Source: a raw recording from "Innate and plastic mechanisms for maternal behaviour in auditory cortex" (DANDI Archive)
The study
The authors image calcium in excitatory or inhibitory neurons of the auditory cortex of female mice while playing pure tones, recorded pup distress calls and altered calls. They compare pup-naive virgins with females that have experience of pups, and also examine the role of oxytocin.

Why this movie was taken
It is one of many recordings collected across animals, stages and sound sets, and was not chosen for what it shows. The mouse is a C57BL/6 virgin female co-housed with a mother and litter (5 days according to the file), imaged when she had just begun to retrieve pups. Pitch-shifted versions of one pup call (file label 71b, listed as a prototype) were played; sound times are not stored. One grey panel shows in vivo two-photon imaging of a calcium indicator (type not recorded) in inhibitory neurons; brighter means more calcium. The clip is an excerpt of 58.62 s, about 0.26 s per frame. A running mean of 5 frames (1.3 s) blurs fast events; fine grain is photon noise. Motion and bleaching are not corrected. Contrast is fixed; scale is not recorded; the picture may be rotated or mirrored.

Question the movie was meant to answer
Do inhibitory neurons in the auditory cortex change their calcium signal while pitch-shifted pup calls are played, and if so which cells and when?

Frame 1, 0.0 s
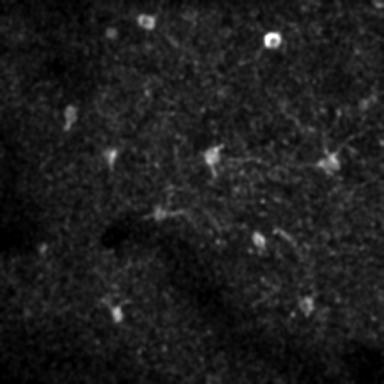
Sparse GABA-releasing interneurons, about a dozen cell bodies in this plane, are sitting among unlabelled neurons, mostly excitatory in cortex, whose firing they restrain. When an interneuron spikes, voltage-gated channels admit calcium, the indicator brightens, and the signal decays over hundreds of milliseconds or longer as pumps clear the ion. In other work, such cells sharpen tuning and timing in auditory cortex, and inhibition to pup calls is reshaped as females gain maternal experience. Here a co-housed virgin that has just begun retrieving hears pitch-shifted versions of one call, which tests how far these cells' responses tolerate a change in frequency.

The cells look structurally intact and differ in resting signal. Several multipolar somata extend thin, smooth-looking dendrites, and the fine mesh between them is probably labelled neurites of this and other planes. The brightest cell is a ring around a dim centre, as expected when the indicator is kept out of the nucleus; its brightness could mean frequent firing, but equally high expression or calcium overload. The dark, branching band without labelled cells is probably the shadow of a blood vessel nearer the surface. One frame cannot separate activity from expression, so this is only the reference for later changes.

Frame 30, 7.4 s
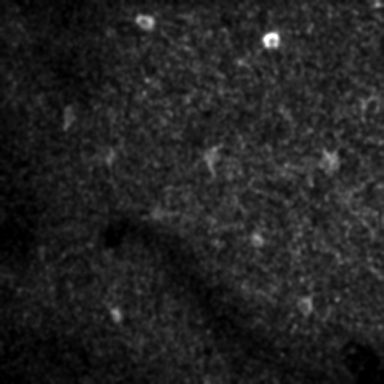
The multipolar interneurons were probably coming down from a shared bout of firing when the clip began, so the first frame was not a resting reference for them. Their somata lose about 40% of their signal within 1.5 s and reach roughly half by 3.8 s, and their dendrites sink into the background, as expected when spiking stops and pumps clear calcium. The oval cell falls by about a quarter and then holds, and the brightest ring-shaped cell first gains signal, so the fall is not general bleaching. The compact cell across the vessel shadow peaks later, near 0.8 s, so each cell keeps its own schedule.

The rightmost multipolar cell recovers by about 5.5–6 s, when the small multipolar cell beside the vessel shadow also reappears, probably from renewed firing. By 7.4 s the neurite mesh is brightening broadly, about 30% above its level half a second earlier. The oval cell does not lose signal; it only stands out less as its surroundings rise. Activity spreading through many fine processes is the likeliest cause. Sound or a change in arousal could drive it; without sound times neither can be assigned.

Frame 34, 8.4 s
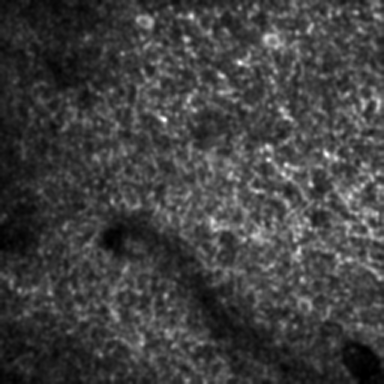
A burst of calcium has probably swept through the labelled neurites across the field. The tissue's mean signal climbs to about 2.5 times its earlier level by 8.4 s, and almost the whole labelled area brightens together. Allowing for the running mean, the rise began near 7.7 s and took most of a second, as expected for a calcium transient. Thin, beaded neurites stand out, and round unlabelled gaps emerge between them, probably cell bodies of excitatory neurons that the processes surround.

Most somata do not fade. The oval, central, rightmost and compact cells all gain signal but lose contrast against the mesh. A shift in focus would exchange some structures for others, yet hardly any dim here, the vessel shadow stays in place, and the dark hole, probably a vessel lumen, gains contrast without a narrower edge. The brightest ring-shaped cell is the exception: it loses about 15% while everything around it rises. Inhibition from other interneurons could silence it, although a small change in focus could affect one cell. Sound or arousal could drive such a widespread burst, but neither is recorded at this moment.

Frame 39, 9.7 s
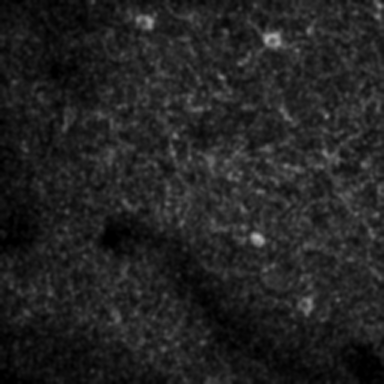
The neurites are probably clearing their calcium, ending the burst. The mesh falls from its 8.4 s crest to about 1.3 times the earlier level by 9.7 s, so beaded neurites dim almost everywhere. The round unlabelled gaps and the probable vessel lumen lose contrast simply because the tissue around them darkens. Allowing for the running mean, the fall takes about a second, gradual enough for clearance by pumps.

The somata now part company. The oval interneuron becomes distinct again by 9.7 s and is gaining signal while the mesh falls, which suggests firing of its own. The brightest ring-shaped cell is lowest near 9.5 s, nearly 40% below its signal before the burst and about a second after the mesh crest; calcium draining from a silenced, previously active cell would produce that lag. The rightmost and central multipolar cells also sink below where they stood before the burst, although the rightmost one's dendrites stay faintly traceable. Feedback inhibition among interneurons could follow shared excitation in this way, though a slight change in focus in some cells is not excluded.

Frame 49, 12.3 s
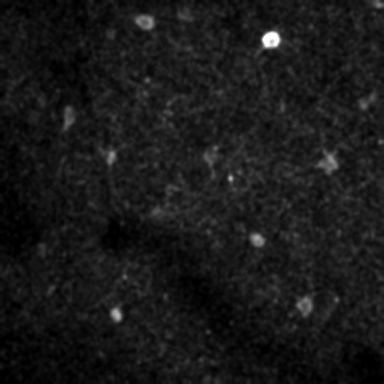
Individual interneurons fire in turn after the shared burst, while the neurite mesh is already back near its resting level. The oval cell rises to a peak at about 10.8 s, roughly half above its level before the burst, and falls back by 12.3 s. The compact cell across the vessel shadow nearly triples between 10.0 and 11.5 s and is dimming by 12.3 s, as is a tiny bright spot, perhaps a swelling on a neurite. The rightmost multipolar cell recovers from its dip over the same period, with thin dendrites visible beside its soma.

The brightest ring-shaped cell doubles from its low point and overshoots its earlier level, becoming a thick, partly saturated ring. Release from inhibition could produce such a rebound. Staggered peaks with a quick rise and slower fall suit calcium transients, and the fine pattern of tissue between the cells resembles that before the burst, so a large change of depth is unlikely. Responses to the end of a sound, or activity set off by the burst itself, could delay these cells by two to three seconds. Without sound times, neither can be called a call response.

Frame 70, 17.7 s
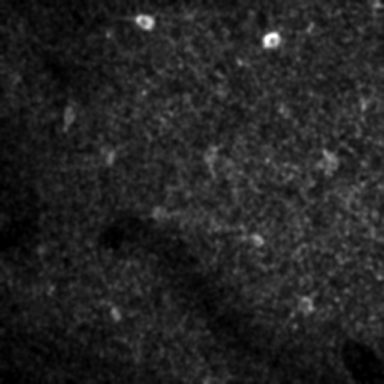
The interneurons are probably active one by one between shared events, until neurites across the field begin to brighten together again. The rightmost multipolar cell shows a fine dendrite rising from its soma until about 14.1 s, loses some 40% of its signal by 15.4 s and returns by 16.9 s. The central multipolar cell holds roughly level through its neighbour's dip. Falling and renewed firing in one cell fits this better than a change of depth shared by both.

The ring-shaped cells move in opposite directions: the brighter one drifts down by about a fifth from 12.3 to 17.7 s, while the other climbs by about 60% and shows a short process, probably from rising activity. The compact cell across the vessel shadow continues its slow decline until about 16 s. By 17.7 s speckled neurites brighten by more than a third over their recent level, most strongly around the rightmost multipolar cell, much as at the start of the earlier burst. The probable lumen stands out again because its surroundings are brighter. Without sound times, the cause of this second rise is not established.

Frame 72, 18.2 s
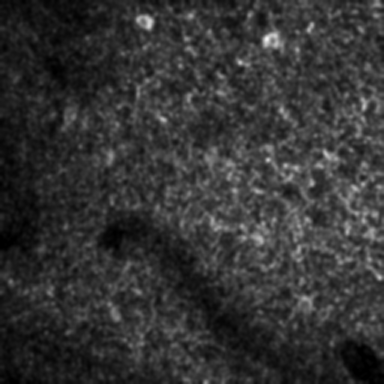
A second burst of calcium is probably spreading through the neurites, starting 10.2 s after the first began. The tissue's signal doubles by 18.2 s, and the beaded processes outline round unlabelled gaps beside the rightmost multipolar cell, probably excitatory somata. The processes resemble those that lit up at 8.4 s, so the same neurites appear to be recruited again.

Most somata join in rather than fade. The central, small left and rightmost multipolar cells gain signal, although the mesh hides their outlines; the rightmost cell's brightest part is a short streak, probably a proximal dendrite. The brightest ring-shaped cell again loses signal as its surroundings rise, as in the first burst, which makes a consistent inhibitory input to that cell more plausible. A repeated depth shift remains possible for single cells, but it would not brighten nearly all the tissue, and the vessel shadow does not move sideways. A sound or a timed change in arousal could set this interval. Sound times are not stored, so a call response is a reasonable guess, not a demonstrated one.

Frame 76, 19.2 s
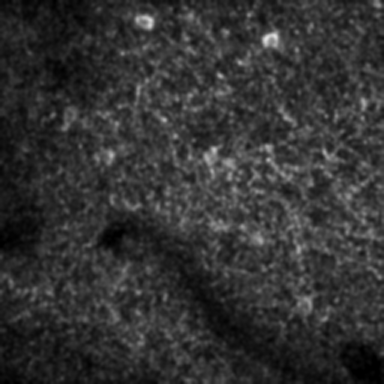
The second neurite burst has crested and is beginning to clear, while some multipolar interneurons stay active after it. The mesh peaks at about 18.7 s, at 2.4 times its resting level, and is still nearly twice that level at 19.2 s. Its gradual fall suits calcium clearance, and the probable vessel lumen becomes less distinct because the neurites around it are dimming.

The somata do not follow the mesh exactly. The central multipolar cell re-emerges with a short process and has reached its highest signal so far in this burst, and the small left multipolar cell is still rising; both outlast the neurites, as expected for sustained somatic firing. The brightest ring-shaped cell was lowest at the mesh crest and now starts to recover, sooner than after the first burst. The rightmost multipolar cell shows mainly a forked streak, probably proximal dendrites carrying more calcium than its body, although a small change in focus could also alter that shape. The cell nearest the lumen rises and falls with its surroundings, so its changed outline is weak evidence for anything but the brighter mesh.

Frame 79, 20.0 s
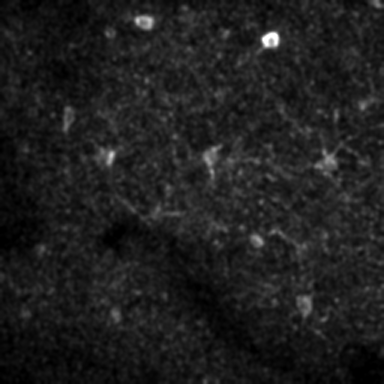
The neurites have nearly finished clearing their calcium, while the small left multipolar cell stays active. The mesh falls to about 1.2 times its resting level by 20.0 s, uncovering somata on both sides of the vessel shadow. The small left cell holds roughly double its signal before the burst, and the central cell also remains raised. The rightmost cell regains a star-shaped body beneath its forked streak, with thin dendrites continuing outward, which supports reading that streak as its proximal dendrites. Smooth dendrites also appear beside the oval cell and along the vessel shadow.

The oval cell becomes compact as the mesh leaves, but its signal only falls back to its usual level. After the first burst it climbed instead, so that earlier rise was probably separate firing rather than a fixed effect of the return. The brightest ring-shaped cell again overshoots its level before the burst and thickens towards saturation, a second rebound after a dip. Release from inhibition would explain both. The same burst can thus be followed by different activity in different interneurons, although no call response can be assigned without sound times.

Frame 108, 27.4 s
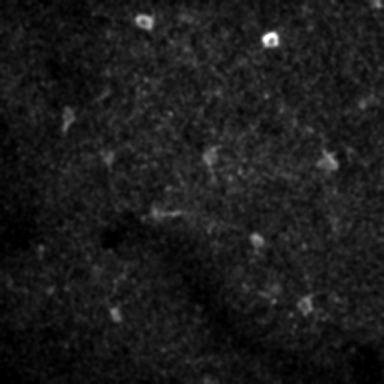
The interneurons return to separate activity, and the clearest change is in the rightmost multipolar cell. Neurites reach their resting level by about 21 s, but that cell's body stays bright until 22.3 s, then loses half its signal by 26.1 s. The central multipolar cell declines only slightly and the oval cell holds steady, so neither bleaching nor field-wide silencing explains the loss.

By 27.4 s the rightmost soma is bright again, its return taking about 1.5 s against nearly four for its fade, as with spike-driven calcium entry followed by slower clearance. The dendrite along the vessel shadow reappears about the same time. The small multipolar cell on the central cell's other side peaks at about 22.3 s, falls to roughly half by 24.6 s and does not recover, so the two cells differ in activity. The brightest ring-shaped cell drifts slowly down while the other gains a little. Small changes in focus could contribute to the changing outlines, but the fine background pattern changes only slightly over this period. These slow, cell-by-cell changes are probably spontaneous; without sound times no call response can be assigned.

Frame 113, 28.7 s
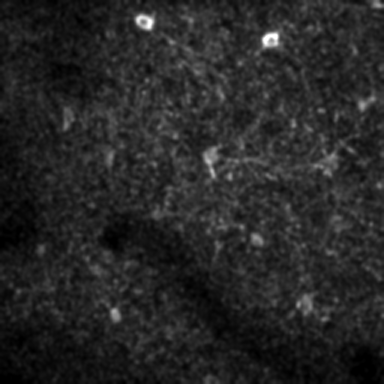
A third event begins on the same 10.2 s schedule, but it recruits the neurites weakly and selected somata strongly. The mesh rises by only about 45% by 28.7 s, far less than the doubling seen at 8.4 and 18.2 s. The central multipolar cell instead gains more than half, with a straight proximal process and long dendrites lighting up toward the rightmost cell. Calcium entering soma and dendrites together would do this, as when spikes travel back into dendrites. The left ring-shaped cell also rises by about half, and the compact cell across the vessel shadow brightens.

The rightmost multipolar cell does not join in: its body holds or dims slightly after 27.4 s while its outward dendrites sharpen. The brightest ring-shaped cell shows no early dip this time.

One event differing in strength and in the cells it recruits suits a changing input, such as another pitch version of the call, better than a fixed mechanical displacement. The even spacing suggests a timed cause, most simply the sounds, but their times and pitches are not stored, so this remains a guess.

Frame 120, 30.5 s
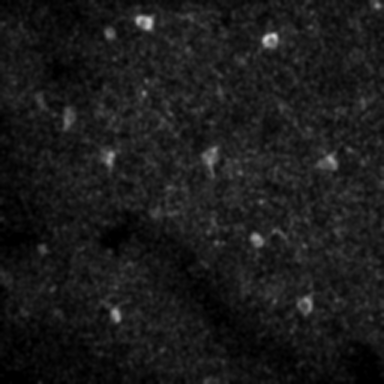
The third event moves through a succession of interneurons as its weak neurite signal clears. The mesh crests near 28.9 s, at about 1.5 times its resting level, and is back near rest by 30.5 s. The central multipolar cell and the left ring-shaped cell peak near 29 s and then fall; the central cell's long dendrites fade with its soma, as expected when firing stops and calcium is cleared.

Other cells peak later. The small multipolar cell on the central cell's other side roughly doubles to a maximum at about 30.0 s, and a round soma beside the left ring-shaped cell, barely visible before the event, more than doubles at the same time. Both are declining by 30.5 s. A curved dendrite beside the oval cell appears and shortens, while the oval cell itself hardly changes. The brightest ring-shaped cell now loses about a third of its signal, later than in the earlier bursts, which could reflect delayed inhibition. These different delays argue against one movement shifting all cells at once. They are probably calcium changes within an event whose trigger, perhaps a sound, is not recorded.

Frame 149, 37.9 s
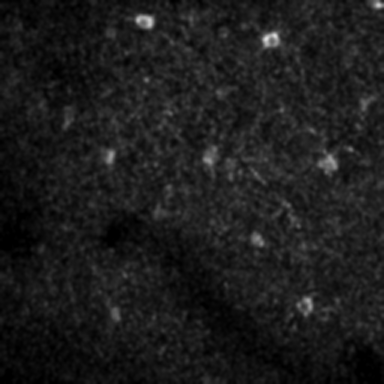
The interneurons run through separate rises and falls after the third event, with the neurites near rest. The central, rightmost and small left multipolar cells decline together to a low at 33.0 s, as expected when calcium is cleared. The brightest ring-shaped cell recovers over the same period to a partial peak near 34.6 s, so bleaching cannot explain their fade. The compact cell across the vessel shadow peaks near 31.5 s and loses more than 40% by 33.0 s, a fast fall that suits the end of a transient.

The cells return at different times. The left ring-shaped cell and an elongated soma far from the vessel peak together near 35.3 s; the elongated cell then loses nearly half within about 1.5 s. The central multipolar cell is highest at 36.1 s, with its lower process visible, whereas the rightmost and small left cells are brightest by 37.6–37.9 s. Several somata therefore rise without a field-wide neurite burst, probably through spontaneous firing. By 37.9 s thin neurite segments emerge between the central and rightmost cells, and the mesh as a whole has only begun to brighten.

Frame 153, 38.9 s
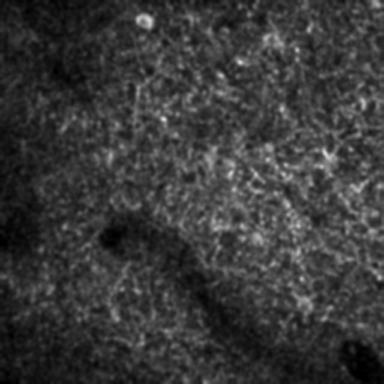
A fourth burst of calcium is probably spreading through the neurites, again 10.2 s after the last event began. The tissue's signal more than doubles by 38.9 s and is still rising, restoring the strength of the first two bursts after the weak third one. The rightmost multipolar cell's body gains signal too, with a bright fork continuing into thin dendrites, much as in the second burst, so the same dendrites seem to be recruited.

The compact cell across the vessel shadow and the oval cell also gain signal, although the mesh reduces their contrast and a curved process appears above the compact cell. The right-hand ring-shaped cell dims until it is hard to separate from the neurites, its fourth loss of signal around an event, whereas the left one holds its level. A consistent inhibitory input to one cell would explain this, though a slight focus change is not excluded for it. The probable lumen stands out because its surroundings brighten; it does not move. The steady interval suggests a timed trigger, most simply the call playback or arousal caused by it, but sound times are not stored.

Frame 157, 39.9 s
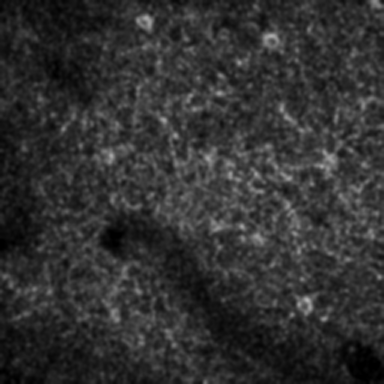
The fourth neurite burst has passed its crest and is clearing, though the mesh is still well above rest. It peaks at about 39.2 s and has fallen only to about 1.8 times its resting level by 39.9 s, a gradual decline that suits calcium clearance. The probable vessel lumen loses contrast as the neurites around it dim.

The right-hand ring-shaped cell passes its lowest signal near 39.7 s, half a second after the mesh crest, and its rim is just beginning to recover. The lag again suits calcium draining from a silenced cell better than a movement that would alter cell and mesh together. The left ring-shaped cell loses about a fifth of its signal from 39.2 s and shows a short pointed process. The rightmost multipolar cell's body stays bright as the mesh falls, so it becomes distinct beneath its fork, with a thin dendrite extending toward the central cell; it is probably still firing. The cell nearest the lumen keeps most of its gain as the mesh falls, which suggests a response of its own. The cause of the burst remains unrecorded.

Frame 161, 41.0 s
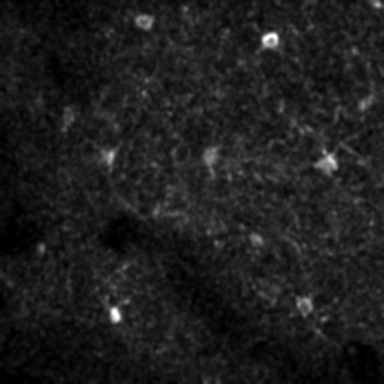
The compact interneuron across the vessel shadow fires strongly as the shared burst ends. Its signal doubles between 39.9 and 41.0 s and partly saturates, while the neurite mesh falls to about 1.1 times its resting level. A rise in one cell against a falling background is difficult to explain by fading neurites, and no neighbour gains as much, so a calcium transient is likely. The same cell rose late after the first burst, so it may answer the end of a sound or be released from inhibition, though a small focus change could add to its brightness.

Other cells differ. The star-shaped rightmost cell gains further and is at its brightest for this burst, and a thin dendrite appears along the vessel shadow. The right-hand ring-shaped cell climbs steeply from its low point towards saturation, repeating its rebound, whereas the left one falls a little. The oval cell sinks to its resting level with the mesh, showing no rise like the one after the first burst. The late activity therefore belongs to particular interneurons rather than the whole field. Without sound times its trigger cannot be named.

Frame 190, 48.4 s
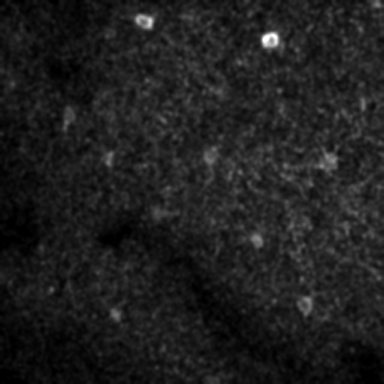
The compact cell across the vessel shadow completes a calcium transient, the others go their own ways, and the neurites then start a fifth burst on schedule. The compact cell peaks near 41.5 s, loses half its rise by about 43 s and is back near rest by 45.8 s. A fast rise and slower fall in one cell, outlasting the neurite signal by seconds, is what firing followed by clearance would produce.

The rightmost multipolar cell loses its outer dendrites by 42.2 s and fades slowly, and the ring-shaped cell on that side stays near saturation. The left ring-shaped cell, the elongated soma and the soma beside the vessel shadow instead climb to a shared maximum near 47 s, with the neurites at rest. They may be firing together spontaneously. A bright spot near the central cell, perhaps a neurite swelling, fades between 42.2 and 44.5 s, and the oval cell holds steady, so bleaching is unlikely.

At 48.4 s speckled neurites appear, mainly around the rightmost cell, and the tissue is about a fifth brighter than just before. The interval favours a timed trigger, though no sound is recorded here.

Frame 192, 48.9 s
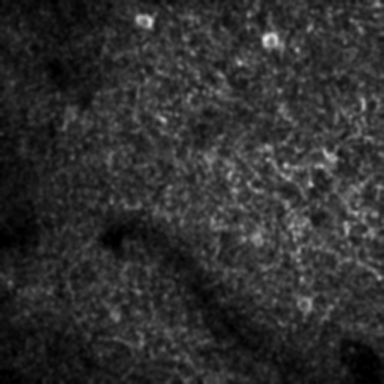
A fifth burst of calcium is probably filling the neurites, 10.2 s after the fourth. The tissue's signal is about 1.8 times its resting level at 48.9 s and still rising. The rightmost multipolar cell's brightest part is a short streak at the base of its upper dendrites, and a beaded dendrite running toward the central cell brightens. In other work, GABA-releasing interneurons carry fewer spines than excitatory neurons [PMC11900613], so smooth or beaded processes are expected. Round unlabelled gaps open below that soma, probably excitatory cell bodies with interneuron processes around them.

The central and oval cells gain signal but lose contrast in the mesh, and the small left multipolar cell changes little. The right-hand ring-shaped cell falls from saturation to a thinner rim, losing over a quarter of its signal while almost everything else rises. That repeated opposite change makes inhibition of this cell during bursts a strong candidate, although a slight focus change could contribute. The probable lumen gains contrast from its brighter surroundings. The regular return favours an evoked response, probably to the calls or to arousal they cause, but sound times are not stored.

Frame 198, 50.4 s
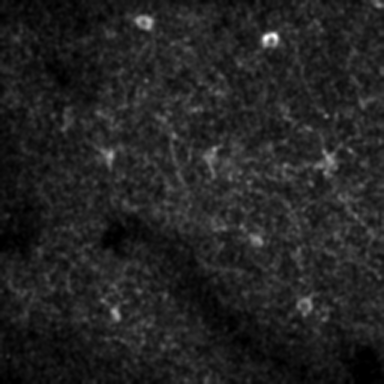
The fifth neurite burst is clearing, and the somata recover on separate schedules. The mesh crests at about 49.4 s, at a little over twice its resting level, and falls to about 1.3 times by 50.4 s, so the probable vessel lumen loses contrast. The small left multipolar soma gains as the mesh falls, and a smooth, slender dendrite is exposed between it and the central cell. The rightmost cell becomes distinct as a star with upper dendrites, which again identifies its bright streak as proximal dendrite.

The right-hand ring-shaped cell is dimmest near 49.7 s, at about half its level before the burst, and then recovers sharply. This repeats the dip, short lag and rebound of the earlier strong bursts, as release from inhibition would. The left ring-shaped cell falls by a more modest amount. The compact cell across the vessel shadow starts to brighten only at 50.4 s, as the mesh leaves, as it did after the first and fourth bursts. A delay of that kind suggests activity late in the same cycle, perhaps linked to the end of a sound, but the stimulus is not recorded.

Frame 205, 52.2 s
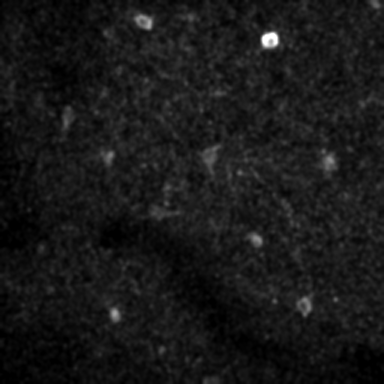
The compact cell and the small left multipolar cell fire late, as the last of the neurite signal clears. The compact cell across the vessel shadow peaks near 51.2 s, about 60% above its level at the mesh crest, then loses some 30% by 52.2 s. The small left cell peaks at the same time and declines with it. A rise and fall in two widely separated cells, after the mesh has dimmed, suits calcium transients late in the cycle. Compact-cell peaks also followed the first and fourth bursts, though by slightly different delays, so a fixed movement is a weaker explanation.

The rightmost cell sheds its upper dendrites and shrinks from a star to a soft, rounded soma as its signal falls. The central cell also loses signal, though a triangular body with one upper process remains visible against the darker neurites, and the slender dendrite beside it is lost by about 51.7 s. The right-hand ring-shaped cell rises above 2.5 times the signal of a typical soma and nears saturation again, completing its rebound. A small focus change cannot be ruled out, and sound times are missing, so no pitch can be attached to these responses.

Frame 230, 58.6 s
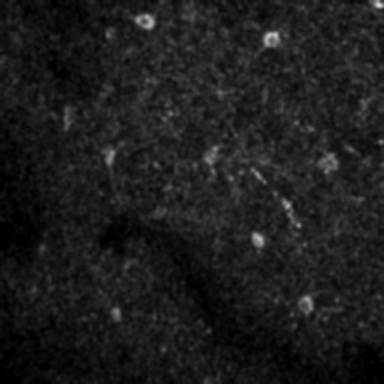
A group of interneurons fires together outside the ten-second schedule, and single cells and one neurite follow. Near 56 s the central multipolar cell lights up with its long dendrites, the left ring-shaped cell rises, and a small soma at the far side of the vessel shadow increases about fourfold to a peak at 56.3 s. The mesh gains only about a fifth. The right-hand ring-shaped cell loses nearly half its signal between 55.0 and 56.8 s, again falling as others rise, and the rightmost soma, low since about 54 s, returns slowly as a lobed body.

The oval cell then doubles to near saturation at about 57.4 s and falls back by 58.6 s. A beaded neurite between the central and rightmost cells brightens after 56.6 s far more than the mesh around it. Calcium entry could produce both. A slight sideways shift of the tissue also occurs in these last seconds, so the animal may have moved, and focus or arousal could contribute.

This activity precedes the next event, whose first brightening is just visible as the clip ends. It is probably spontaneous or linked to movement rather than to a call on the regular schedule.

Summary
GABA-releasing interneurons restrain neighbouring cortical neurons; when they spike, calcium enters and the indicator brightens, then fades as calcium is cleared. The main event is a burst of calcium in the labelled neurites, probably evoked by sound, that returns every 10.2 s with crests near 8.4, 18.7, 28.9, 39.2 and 49.4 s. Four bursts raise the tissue's mean signal to 2.2–2.5 times its resting level within about a second and clear in another second or so; the third reaches only 1.5 times. Displacement through focus explains them poorly: nearly all tissue brightens in the strong bursts, the fine pattern matches neurites faintly visible at rest, the vessel shadow stays in place, and the vessel lumen gains contrast without a sharper edge. Most somata gain signal too and are merely hidden by the mesh. The brightest ring-shaped cell instead loses signal around each event, by up to about half, and rebounds. The compact cell rises late after the first, fourth and fifth bursts. Between bursts, cells rise and fall separately, and near 56 s a group fires off the schedule.

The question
Inhibitory neurons probably do respond, but the movie cannot prove that calls are the cause, because sound times are not stored. The bursts keep a fixed 40-frame cycle. Two other recordings from this animal and two from another show rises at nearly the same phase, counted from the start of recording, while one from a third animal does not. Timed playback fits this better than a join between recording blocks, which should mark every recording. Neurites across the field respond soonest. The central cell with its dendrites and the left ring-shaped cell gain most in the third event, whereas the brightest ring-shaped cell is suppressed. The weaker third event could reflect a different pitch, but pitch order is unknown. Sound can also cause small movements that drive cortical activity [PMC9905016], so arousal is an alternative or added cause. Stimulus times, behavioural video and averages by pitch are needed.

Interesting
First, neurites respond far more uniformly than somata. Many interneurons outside this plane may contribute processes to the mesh, or dendrites may receive shared excitation that makes few bodies fire strongly. I am fairly confident that this is calcium rather than displacement, less so that it follows sound. Volumetric imaging with a calcium-insensitive second fluorophore and silent trials would test it; thin processes are especially sensitive to axial motion [PMC7318612].

Second, one very bright interneuron dims around every event, often about half a second to a second after the mesh crest in its lowest signal, then rebounds. It may be inhibited by other interneurons, although focus could contribute in a single cell. Confidence in suppression is moderate. Cell-type labelling and depth-corrected imaging would test it.

Third, different cells follow different bursts: the compact cell peaks about two to three seconds after the first, fourth and fifth crests, most strongly at 41.5 s, and the oval cell climbs only after the first. Such late activity could be a response to sound offset, release from inhibition, or chance firing. The oval-cell flare near 57.4 s and the beaded neurite that follows fall outside the schedule, and a small movement accompanies them. Confidence in a call-specific response is low; many repeats with known pitch would settle it.

